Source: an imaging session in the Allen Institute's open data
# Two pauses and a rebound: how a familiar image passes through the visual cortex of a mouse that sits still

A picture flashed on a screen might be expected to raise activity in primary visual cortex. In this mouse, sitting still and seeing a familiar picture yet again, it lowered it. A few neurons were excited and at least twice as many were mildly suppressed. The whole column went through a stereotyped sequence: a pause during the image, a burst as the image vanished, a second pause, and a rebound on a blank screen. When the mouse ran, the rebound shrank to a quarter or less and the image responses grew.

By the usual standards the running cortex was the better sensory device. Yet this mouse did its job while still and neglected it while running. The session therefore separates two things that are easily confused: how strongly cortex responds, and whether the animal uses the response.

## The circuit and the experiment

Primary visual cortex (V1) receives its main input from the thalamus in layer 4, which feeds layers 2/3 above and layer 5 below. Inhibitory neurons throughout the column limit how many excitatory cells respond and for how long.

Here a seven-month-old female mouse expressed the calcium indicator jGCaMP8s in excitatory and inhibitory neurons alike, tethered to ribosomes to concentrate it in cell bodies. Eight stacked planes, each 400 µm across and nominally 63 to 311 µm deep, were imaged 10.7 times a second. They yielded 3,212 neurons after a few duplicates were removed. Activity is given as the percentage change in fluorescence (ΔF/F), and differences in activity as percentage points.

The mouse was at a late training stage of a change-detection task, so the pictures were presumably familiar. One of eight natural images flashed for 0.25 s every 0.75 s, and licking when the image changed earned water. The hour held 258 changes and 181 omitted flashes. Five minutes of grey screen came before and after, and a 30-second film shown ten times closed the session. All numbers describe this one session unless credited to other work.

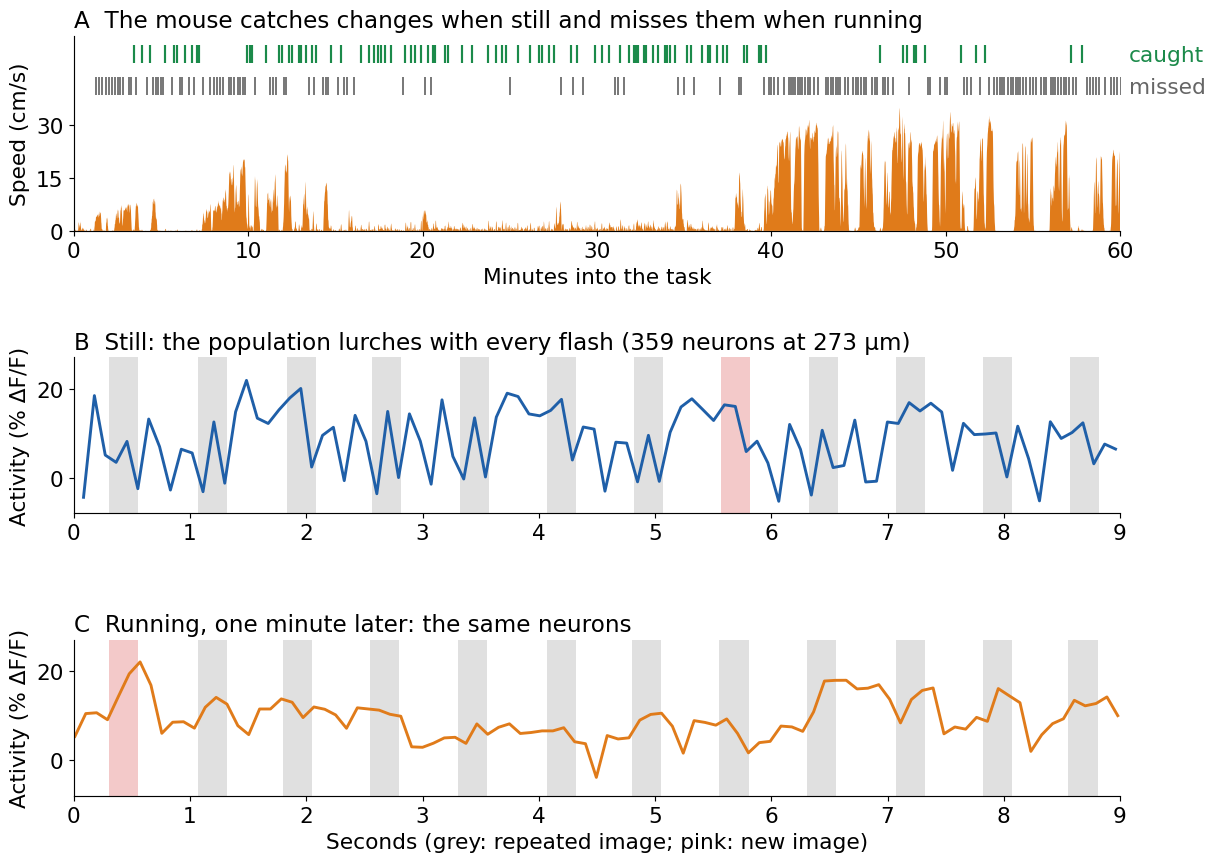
Between minutes 11 and 40 the mouse mostly sat still and caught 70 of 99 changes, typically licking within half a second. In the last 20 minutes it ran in long bouts and caught 11 of 100. Over the hour it caught 60% of changes that arrived while it was still (below 2 cm/s) and 8% of those that arrived while it ran (above 8 cm/s). Most running came late, when thirst may have waned, but even before minute 40 it caught only 2 of 18 changes while running. Stillness was not sufficient: during late rests it caught only 6 of 35. The lower panels show nine seconds of each state, a vivid example of swings large enough to see without averaging across flashes.

## 1. In the still mouse, each flash sets the column ringing

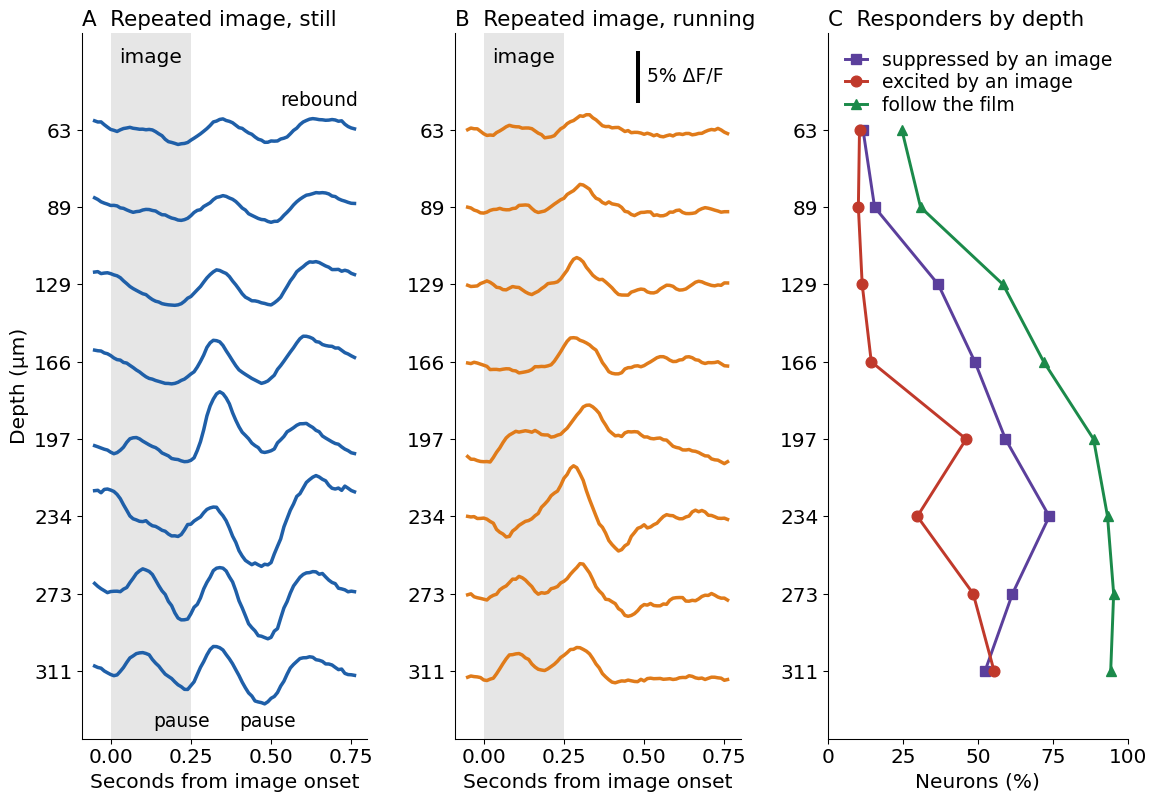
The deepest neurons peaked about 0.10 s after image onset. Activity at every depth then reached a low near 0.2 s, with the image still on the screen. A burst followed at about 0.33 s, a second pause at 0.48 s, and a rebound at about 0.62 s. At 273 µm, mean activity fell from 10% to 2% in the second pause and then recovered almost completely. The three peaks are roughly a quarter of a second apart, a rhythm near 4 Hz.

The rebound is the cleanest marker of this pattern, because nothing on the screen changes at that moment. It averaged 4.5 points across all neurons when the mouse was still and 0.5 at the same moment when it ran. In stillness 88% of neurons moved upward with it, against 52% in running. Running also brought the second pause forward in several planes. Measured from each plane's own low point, about a quarter of the rebound remained, most clearly at 234 µm. Fluctuations at 3–5 Hz weakened at 15 of 16 clean starts of running and strengthened at all 7 clean stops.

Time in the session does not explain the difference, since within the last 20 minutes the rebound was 3.6 points at rest and 0.3 in running. It was full-sized when the wheel was motionless and the mouse was not licking. At least 70% of it survived a deliberately severe subtraction of the glow surrounding each cell. Nor was it a sign of inattention, for it was largest, 4.9 points, during the mouse's best stretch of work.

Other work has found visually evoked 3–5 Hz oscillations in mouse V1 (Einstein et al., 2017), shown that familiar stimuli evoke such rhythms (Gao et al., 2021), and tied them to the loop between thalamus and cortex (Nestvogel and McCormick, 2022). A plausible mechanism here is that each volley of input recruits a wave of inhibition, from which thalamus and cortex rebound together. Running, or the arousal that comes with it, would damp this by keeping both depolarised.

Two facts argue against a free-running oscillator. The rhythm died within about a cycle when a flash was omitted, and it was much weaker on the long grey screens. Also, the onset and offset of the image are themselves 0.25 s apart, so the stimulus may be pushing the circuit at just its preferred interval. Flashes of other lengths would be needed to tell an offset response from a second beat.

## 2. In stillness, a repeated image suppresses more neurons than it excites

Over the whole hour, a given image from its fifth showing onward excited 7% of neurons and suppressed 16%, counting reliable shifts of at least five points from the preceding grey. Across all eight images, 29% of neurons were excited by at least one and 50% were suppressed by at least one. Just over half of the excited cells answered to a single image.

The surplus of suppression belonged to stillness, for in running an image excited and suppressed about 10% each. The net effect of a repeated image on the population was −2.3 points in stillness and +0.8 in running. Suppression was also shallow, partly because a quiet cell has little activity to lose. Counting only shifts of 20 points or more, 10% of neurons were excited by some image and under 4% were suppressed. The severe background subtraction lowered the suppressed fraction only from 50% to 43%.

The end of the image also recruited cells: 39% of neurons rose just after at least one image vanished. Some were only recovering from suppression, but a fifth to a third of all neurons also climbed above their level on the preceding grey. At 129 and 166 µm the still population had no onset peak at all, and its first rise came as the picture disappeared. A trace of screen light reached the microscope and dimmed with all eight images. It was too faint to explain the suppression, but it suggests that the pictures were darker than the grey, so the burst may be partly a response to brightening.

Sparse did not mean uninformative. The pattern across neurons identified the image on more than 99% of held-out flashes, and the cells that no image excited did almost as well on their own. The likely arrangement is that a few well-matched cells escape a broad inhibition that holds down the rest. Calcium cannot show inhibition directly, however, and some of the apparent suppression is the previous rebound fading. Fading is not the whole explanation, since the still population showed no such net fall when the flash was omitted.

## 3. The column divides between 166 and 197 µm

In the upper four planes, 12% of 1,433 neurons were excited by a repeated image. In the lower four, 43% of 1,779 were. The transition was a step, from 15% to 46% across about 30 µm, and the gap remained among cells of similar signal quality. Running also acted differently at the two ends. It lowered mean activity in the top three planes by about 1 to 2 points and raised it in the lower four by 1.6 to 3.4.

Cell bodies were similarly small from 89 to 234 µm and most numerous at 197 and 234 µm. They were about 40 to 50% larger in area in the two deepest planes. This resembles the passage from layer 4 into layer 5, and direct thalamic input would explain the step. But cell size did not mark the step itself, and the stated depths are shallow for those layers, so the assignment is a guess. The two most crowded planes were also oddly unlike each other: 59% of neurons rose at image offset at 197 µm, against 30% at 234 µm.

Most neurons that ignored the pictures were not blind. Of 1,321 cells excited by no image at onset, offset or change, 64% followed the film reproducibly. Overall the film engaged 55% of upper and 92% of lower neurons, though the mouse ran through much of it, which probably helped. Only about 4% of neurons (2 to 8%, depending on the criterion) showed no relation to anything presented. Nearly all of these lay in the upper planes, and their signals were typically barely above noise. The upper layers appear to be choosy, and eight pictures sample little of what they prefer.

## 4. When a flash is omitted, some cells ramp until the next image

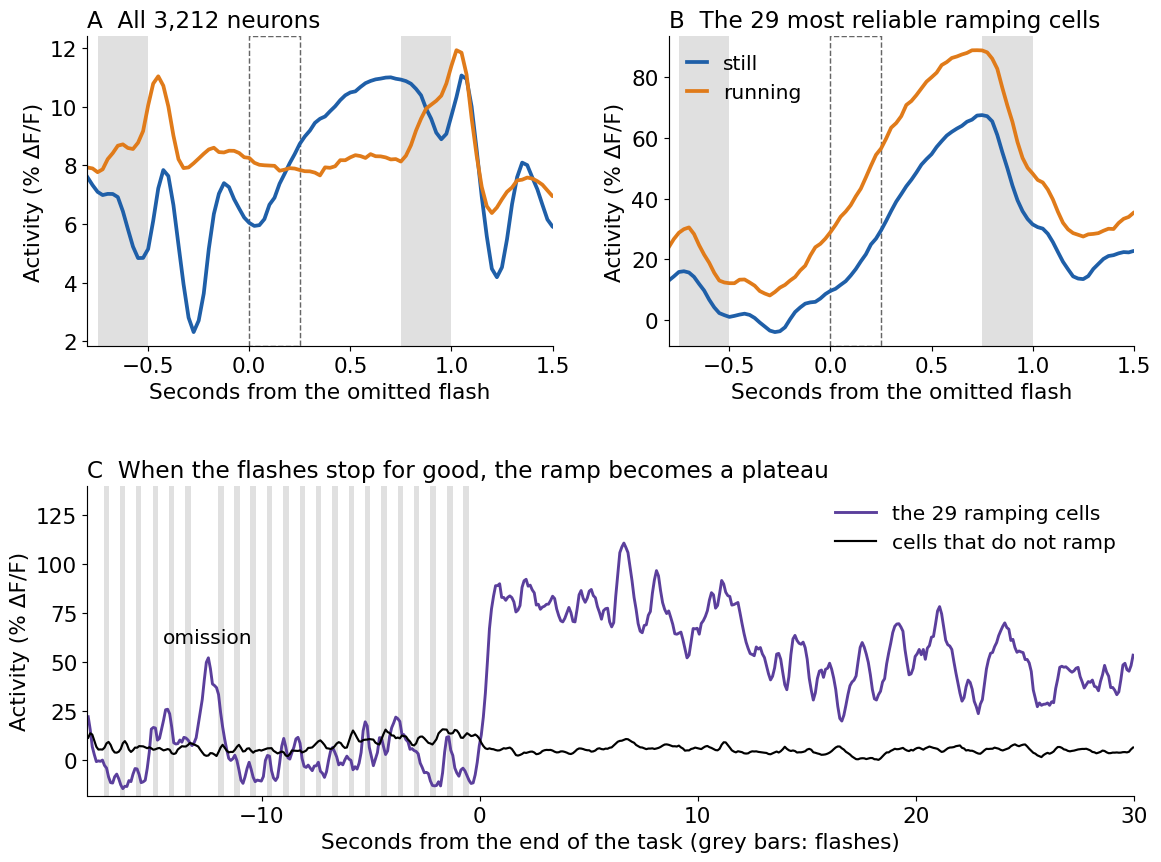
When a flash was skipped (dashed outline), 568 neurons, or 18%, ramped upward until the next image arrived. Two thirds of them were cells that images suppressed, only modestly more than the half found among all neurons. The population as a whole rose by 3.7 points in the still mouse and did not rise in the running mouse (−0.2). During running most of the ramps were smaller, and a decline in the remaining cells cancelled them. The same cortex could thus be reported as having an omission response or lacking one, depending on what the legs were doing.

A small group behaved differently. In 29 neurons, about 1% of the total, the average ramp exceeded its own trial-to-trial scatter. These cells rose by 49 points in stillness and 58 in running, and cells picked on half the omissions behaved the same way on the other half. Nineteen lay in the top three planes, which held only 29% of all neurons. On a grey screen, 59% of them tracked running speed, against 7% of non-ramping cells. Inhibitory neurons expressing the peptide VIP are known to ramp in this way among familiar images (Garrett et al., 2020). These 29 are good candidates, but nothing here identifies their type.

Are they signalling surprise? Their ramp began about 0.3 s before the flash was due, as it did in every ordinary gap, and passed through the expected time without a jump. Normally the next image simply cut it short. The end of the task gave a further test. When the flashes stopped for good, these cells climbed from about 1% to 80% and stayed there for 12 seconds, long after any single flash could have been expected. This happened only once, with the mouse running throughout, and the plateau gave way to about 45% just as it briefly slowed.

The simplest reading is that each image shuts these neurons off and a blank screen releases them. Electrical recordings in the same task likewise found uninterrupted ramps in visual cortex (Nitzan and Buzsáki, 2025). Cortex did not fill in the missing picture either, since cells excited by that picture mostly declined during its omission. A plain preference for grey is not enough, however. Compared with their level during the final grey period, the 29 cells peaked more than twice as high in running and about four times as high in stillness. That excess could be a rebound from suppression or a slowly fading expectation.

## 5. Adaptation takes one flash, and little accumulates over the hour

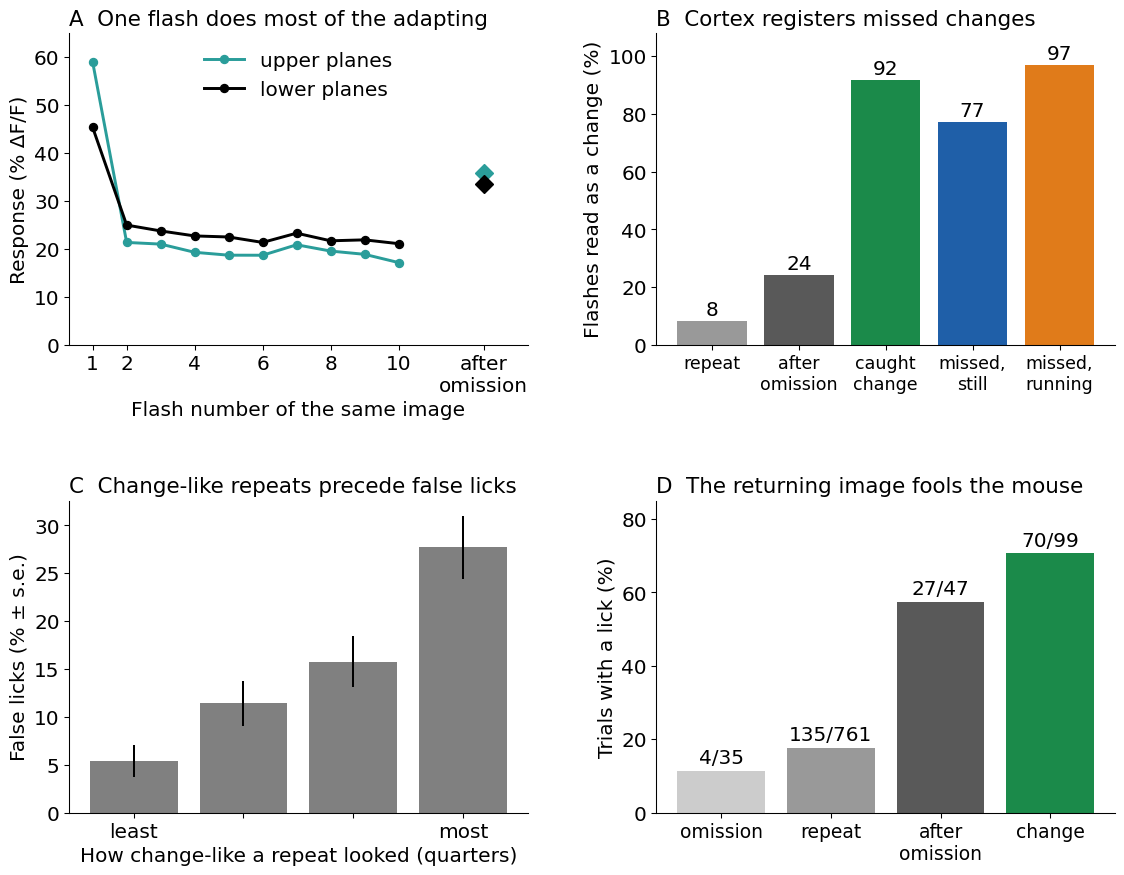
Among 845 neurons excited by a newly changed image, the response averaged 49 points on the first flash, 24 on the second and 19 from the fifth onward, measured on trials not used to choose the cells. Leftover calcium from earlier flashes exaggerates this fall, but even without any baseline correction the lasting reduction was about a third. Upper neurons adapted more, keeping 28% of their first response against 44% for lower neurons. A single omission, which lengthens the gap from 0.5 to 1.25 s, restored between a third and a half of what had been lost.

Running added a nearly constant amount. It raised the repeat response from 14 to 29 points and the change response from 42 to 57. A change therefore evoked three times the repeat response in the still mouse and only twice in the running mouse, although the absolute difference was the same.

Thousands of flashes left little further mark. With the mouse still, the repeat response stayed at 13 to 15 points from the beginning of the hour to the end. The change response in stillness held at 44 to 45 and then dropped to 36 once the mouse lost interest. In running it was as large late as early, which points to state as the cause of the drop.

Synapses that weaken with use and recover over a second or two would produce this behaviour, and have been proposed as the memory that solves this task (Hu et al., 2021). Passing through more such synapses could explain why the upper cells adapt most.

## 6. Cortex registers the changes that the mouse misses

Activity during the 0.25 s of a flash, before nearly all licks, distinguished a change from the preceding repeat on 91% of held-out trials, where chance is 50%. This change pattern appeared on 92% of caught changes and 89% of missed ones. It was most dependable when the mouse was least responsive, appearing on 61 of 63 changes missed while running. It was weaker for changes missed while still, at 47 of 61, so some lapses may have a sensory component.

The mouse also had a peculiar blind spot. During its good stretch it caught every change to two of the images, 12 of 12 each, but only 2 of 13 changes to another. V1 flagged 11 of those 13. Most failures therefore seem to arise beyond this patch of cortex, in motivation or in what the animal has learned to treat as worth a lick.

## 7. False licks are likelier after repeats that faintly resemble changes

Although V1 said little about misses, it did foreshadow false alarms. During the good stretch, the mouse licked after 5% of the repeats whose cortical pattern least resembled a change, and after 28% of those that resembled one most (the bottom and top quarters of 737 flashes). The resemblance was usually faint, and fewer than one in five of these licks followed a pattern strong enough to count as a change. All came at least 0.1 s after the activity in question. The relation held after allowing for the image, wheel movement, time since the last lick and activity before the flash. Chance fluctuations in V1 may push the decision, or preparation to lick may feed back into V1. The recording cannot tell which.

Omissions provoked the same error. The mouse seldom licked at the gap itself (4 of 35), but it licked at 57% of the unchanged images that followed, against 18% of ordinary repeats. Hu and colleagues saw the same bias and explained it by recovery from adaptation. The partial recovery measured here fits that account, but only in part. Across the session, just 24% of returning images carried the cortical change pattern, against 8% of ordinary repeats, and the share was lower still during the good stretch. The mouse was fooled more readily than this readout of its V1 was. A guess is that it responds partly to any sudden increase in drive, or belatedly to the gap, and uses less of the pattern than its cortex makes available.

## What this column does

In this animal, V1 kept an almost perfect record of which picture was present, although each picture excited only a small minority of cells and, in stillness, suppressed many more. Adaptation made a new picture stand out within a single flash. The shared dynamics around that message changed with locomotion, including the sign of the mean response, the ringing and the population's rise during omissions, while the message itself survived. Whether familiarity created the pauses and the rebound remains open, because the session contained no unfamiliar images for comparison.

